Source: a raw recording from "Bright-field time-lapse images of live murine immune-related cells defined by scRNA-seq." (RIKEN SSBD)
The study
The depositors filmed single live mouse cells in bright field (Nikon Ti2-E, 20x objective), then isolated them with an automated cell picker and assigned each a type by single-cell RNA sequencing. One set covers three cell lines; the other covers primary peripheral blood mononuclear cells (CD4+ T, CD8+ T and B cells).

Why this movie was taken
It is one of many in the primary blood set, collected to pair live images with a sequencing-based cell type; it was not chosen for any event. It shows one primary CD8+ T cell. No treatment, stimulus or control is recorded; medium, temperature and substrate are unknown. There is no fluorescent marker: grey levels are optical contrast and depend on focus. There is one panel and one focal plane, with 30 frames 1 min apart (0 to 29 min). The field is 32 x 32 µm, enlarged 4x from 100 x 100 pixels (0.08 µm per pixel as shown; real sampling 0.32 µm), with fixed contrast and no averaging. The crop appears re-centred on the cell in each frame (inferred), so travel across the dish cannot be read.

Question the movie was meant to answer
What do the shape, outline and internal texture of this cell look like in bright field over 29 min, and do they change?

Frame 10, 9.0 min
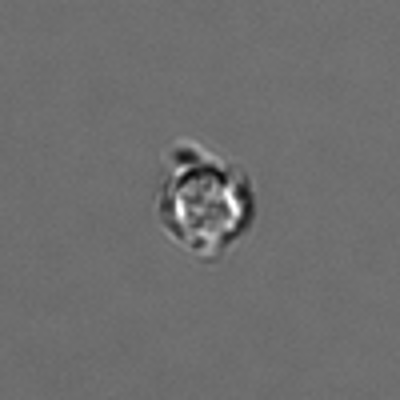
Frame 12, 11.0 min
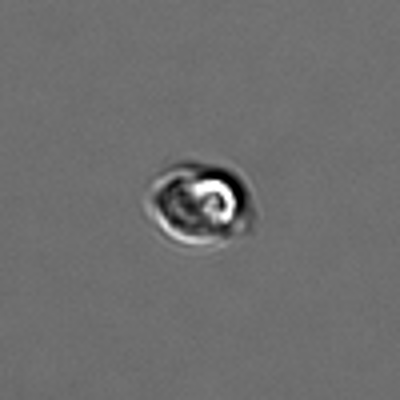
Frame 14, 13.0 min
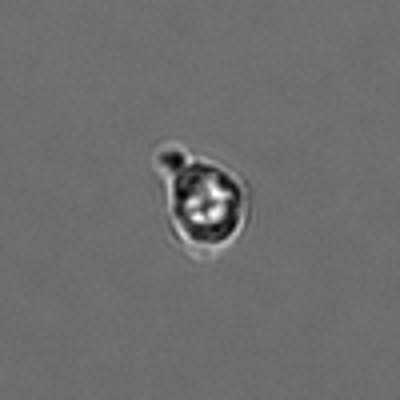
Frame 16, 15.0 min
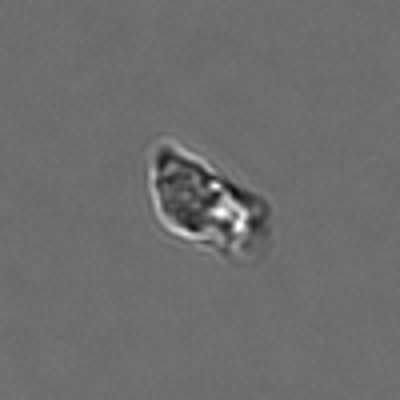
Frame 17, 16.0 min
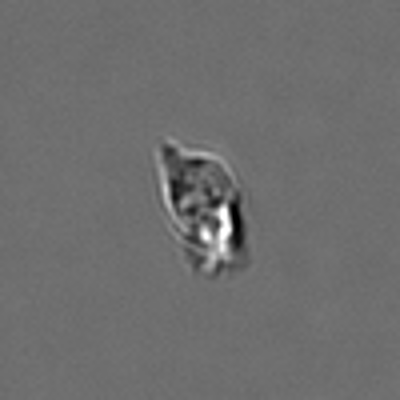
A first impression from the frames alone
Rounding is incomplete: a small rear knob or front tuft marks the old polarity while the body is round. In the frames, the body becomes nearly round at 9, 13 and 19 min, yet a dark knob stays on the trailing side. At 22-23 min a ragged tuft remains at a front-side edge, and by 23 min a dark cap sits opposite it. At 24 min the long axis re-forms with its tip on the former cap's side and its leading knob near the former tuft. The notes measured that the broad heading was kept. Inference: polarity may be stored in a small pinched uropod, or in a patch of front membrane, while the rest of the cortex contracts, so the cell need not choose a new front each time. The 10-11 min states show no distinct knob, so the marker is not always visible.

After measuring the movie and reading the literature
Round-looking T cell often keeps its tail
In half of the frames where this one white blood cell looks compact (6 of 12), a small tail or cap, clear in only three, marks its rear; this did not foretell the next minute's direction, and a hint that it points back along the path just taken rests on hand-placed marks in one cell.

The test this idea needs, whether the remnant predicts the next heading, came out against it. The decisive experiments (rear marker, seconds-scale filming, ablation) cannot be done here.

A migrating T cell has a ragged front and a narrow rear tail, the uropod. The first reader saw this blood CD8+ T cell become nearly round with a knob or tuft left over, and proposed that it stores polarity.

The remnant is partly there. Of 12 compact frames in this one cell, three have a clear dark knob (9, 13, 19 min) and three a weaker rear mark (22, 23, 25 min); the rest have none or are ambiguous. The front tuft is no steady pointer: 96 degrees off the next heading at 22 min, 3 degrees at 23 min.

Faint background texture registers between frames and recovers the travel that the crop hid, supported by a debris speck in another movie. The cell covered 261 um, 228 um net. It was slower in compact frames, 7.9 against 10.1 um/min (p=0.022), but did not stop. A shape cycle in a moving cell fits better than a stop and a new choice.

For the next minute, the rear mark is 42 degrees off, no better than the cell's own headings at random (p=0.45). Six frames would have revealed tight control, with scatter up to 25 degrees, at power 0.81 or more, but not loose control. For the preceding minute it is 21 degrees off (p=0.017). That hint is fragile: past beats future in 5 of 6 frames, p=0.062; adding the ambiguous frames weakens it to p=0.069; and an automatic mark, itself a poor rear finder, does not reproduce it (p=0.12). The hand marks were not blind.

The kept heading has a further problem. In plate4_87 a cell that stays round moves 225 um almost straight in nearly the same direction; net motion is toward lower right in 4 of 5 other movies. Drift may add to this path. Removing the mean velocity leaves the shape-motion link, but that handles only steady drift.

Raw-data limits: one focal plane and 1 min gaps can make a tilted or end-on cell look round. The crop, 4x enlargement and re-centring would not create a 4 um-distant knob, and there is no averaging; enlargement adds no detail.

One of five other movies, CD4+ plate8_6, keeps a clear knob in compact frames; CD8+ plate8_15 rounds without one.

The nearest paper opened, PMC2808253, already ties a stable uropod to migration axis in T cells. What remains is a description of one cell; cause and mechanism are untested.

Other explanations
1) Polarity store that sets the next front. For: marks beat a uniform random direction for the next step (p=0.009), as expected from a kept heading; automatic marks over 12 compact frames give p=0.08. Against: hand marks p=0.45 against the cell's own headings; incoming heading predicts better (26 vs 42 deg); marked and unmarked frames do not differ in turning (9-48 vs 13-114 deg, n=6 and 5, p=0.54). Tight control (scatter 25 deg or less) was detectable with power 0.81 or more; loose control was not. About 10%.
2) Passive drift adds to the straight path. For: plate4_87, round throughout, moves 225 um net at 8.0 um/min, straightness 0.97, heading -41 deg against -28 deg here; 4 of 5 other movies have net motion to lower right. Against drift alone: shape-motion link survives subtracting the mean velocity. A contribution about 55%.
3) Substrate anchor. Against: rear marks move 5.4-16.8 um across the dish per minute. About 5%.
4) Bleb or attached particle. For: knob absent in some frames, no marker. Against: resembles the tapered rear tip seen at 15-18 min. About 12%.
5) Focus or end-on view. Could make some frames look round; unlikely to make the knob (about 5%).

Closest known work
Nearest: PMC2808253 (opened): T cells on ICAM-1; a stable uropod 'could dictate the axis of migration', and its loss with nocodazole gives frequent turning. Same: uropod linked to persistence in T cells. Differs: drug-treated cell line. Left as new: only that one untreated blood CD8+ cell keeps a rear mark in 6 of 12 compact frames, a description rather than a mechanism.
PMC8595366 (opened): the rear of polarised neutrophil-like cells resists reorientation through myosin II; some cells revert to their original polarity. It cites Prentice-Mott 2016 (PNAS; not opened) on directional memory. Differs in cell type, stimulus and confinement.
PMC2581918 (opened): Dictyostelium shape elongation, rotation and oscillation coordinated with movement; other organism.
PMC7028084 (opened): mouse CTLs with lamellipodium and uropod move, 'rounded cells are not' migratory; here compact frames are slower, not stopped, though drift may contribute.
PMC4865483 (opened): T cell amoeboid modes; nothing on a knob in round frames in the passages read.
PMC3619129 and PMC3131241 (not opened): uropod proteins in T cells.

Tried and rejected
Zero-shift background correlation was about 0; a full shift search recovered travel. Automatic protrusion detection does not separate front from rear. The automatic dark-spot mark often picks the front: it lies 136-178 deg from the hand mark in 9 of the 22 compared frames, so it is a poor rear finder, and its failure is reported as a limit on the hand-marked result. A permutation within the six headings (p=0.57) is weak because few arrangements exist. Correction to the first version: it said the marks were placed before travel was computed; frames were viewed first, but background shifts were already printed. Not run: blind second scorer, rear marker, scoring in other movies. Not settled: whether the background is fixed to dish or optics, so stage and fluid drift are not separable; mean subtraction removes only steady drift.

